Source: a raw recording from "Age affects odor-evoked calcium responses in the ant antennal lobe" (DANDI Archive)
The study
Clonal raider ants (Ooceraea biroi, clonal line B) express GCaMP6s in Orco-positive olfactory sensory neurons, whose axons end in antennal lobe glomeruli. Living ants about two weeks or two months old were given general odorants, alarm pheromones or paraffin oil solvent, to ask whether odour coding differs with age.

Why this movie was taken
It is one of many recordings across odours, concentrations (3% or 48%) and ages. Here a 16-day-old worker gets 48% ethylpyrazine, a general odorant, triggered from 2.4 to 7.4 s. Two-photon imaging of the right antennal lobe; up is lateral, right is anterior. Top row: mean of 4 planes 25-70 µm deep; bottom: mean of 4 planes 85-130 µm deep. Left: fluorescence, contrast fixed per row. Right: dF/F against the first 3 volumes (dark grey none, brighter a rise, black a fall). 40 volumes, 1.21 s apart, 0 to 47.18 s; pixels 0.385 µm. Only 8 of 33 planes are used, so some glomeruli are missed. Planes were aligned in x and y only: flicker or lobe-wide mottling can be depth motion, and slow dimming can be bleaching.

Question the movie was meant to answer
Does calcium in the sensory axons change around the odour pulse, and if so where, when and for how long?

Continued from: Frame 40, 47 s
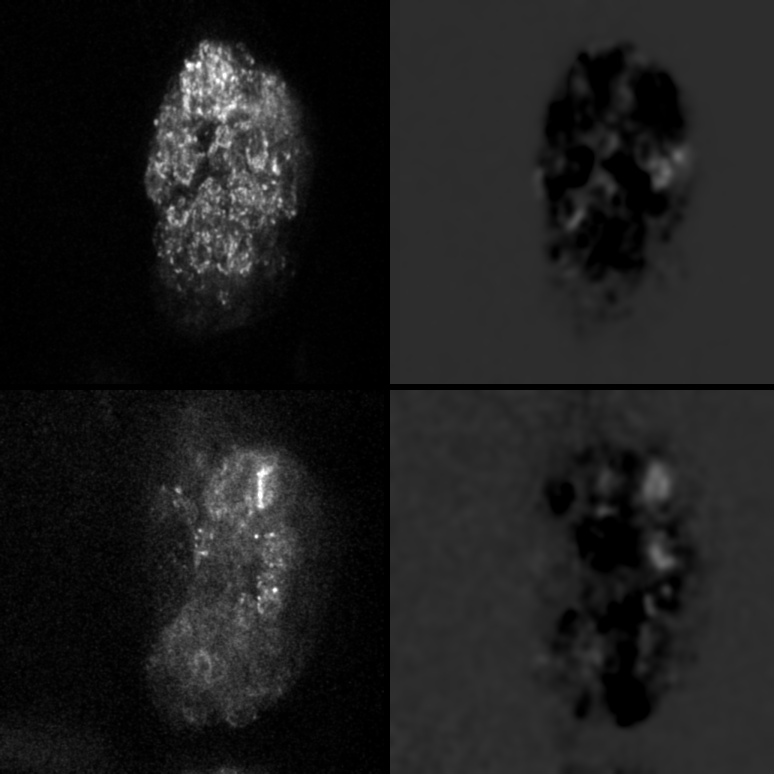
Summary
Olfactory sensory axons that share a receptor are thought to converge on one glomerulus. Odour-driven firing there lets calcium in and brightens GCaMP6s, so this movie reports sensory input to the lobe. Until 5 s the axons showed no clear response; changing glomerular outlines pointed to depth movement. At 6 s, during the pulse and with the lobe back at its resting depth, terminals on the shallow anterior flank and posterior edge began to brighten, reaching about 50% and 70% above rest by 12 to 13 s. From about 10 s, two deep lateral glomeruli brightened as whole ovals, reaching a plateau of about 45% by 17 s. A third deep site, medial to the anterior oval, followed about a second later. Decline was unequal: the posterior oval began to fall around 17 to 23 s and had nearly faded by 47 s, as had the posterior edge, while the anterior oval, the third site and the shallow anterior cluster stayed nearly 20% above rest. Lingering odour, prolonged axonal firing or slow calcium clearance could sustain the signal. Widespread darkening fits drift and bleaching better than inhibition.

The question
The movie answers this largely. Calcium probably rises first in shallow terminals on both flanks, from about 6 s, and very probably in two deep lateral glomeruli from about 10 s: absent at 6 s, they are bright at 17 s, although the shallow ringed glomeruli look similarly placed in both frames. The third deep site (30% by 12 s, still present at 47 s) is a probable response. In another ethylpyrazine trial of the same ant, both shallow flank sites again rose from 5 to 6 s and the anterior oval from about 10 s, whereas the posterior oval rose only weakly and the third site not at all. In the same ant's alarm pheromone trial, none of these sites rose clearly, and the posterior edge darkened. That favours odour-specific responses at the flanks and anterior oval. Full duration is unknown because recording ended first. No solvent trial or odour trace was available. Decreases, a deep medial-posterior patch and a dim, diffuse brightening posterior to the lobe (about 6 to 18 s) remain unresolved, and most planes were not examined.

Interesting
The deep axons respond some 3 to 4 s after the shallow flank terminals, and only after the nominal pulse ends. A shared delay in vapour delivery cannot explain this difference. Receptors of lower affinity may wait for odorant to accumulate on the antenna, or these axons may respond to odour leaving, as many fly sensory axons do (PMC5960692). I am fairly sure of the order, not its cause. A photoionisation detector at the antenna, with pulses of different lengths and solvent trials, would separate the two.

The two deep ovals decay differently: about equally bright at 17 s, they stand at 18% above and 6% below rest at 46 s, near the same depth. Their receptors may differ in affinity, or local interneurons may inhibit one set of terminals more; in flies, presynaptic GABA receptors shorten sensory terminal responses (PMC4994068). I am moderately sure, because drift exaggerates the posterior loss. A concentration series, repeated with GABA receptor blockers and full-volume motion correction, would test this.

The anterior oval contains a narrow, intensely fluorescent strip from 17 to 47 s, already partly visible at 0 s, whereas its dF/F rise fills the oval. The strip could be densely packed axons or terminals with high resting calcium, rather than the only active compartment. This is tentative; a calcium-insensitive co-label and high-resolution stacks would distinguish these.

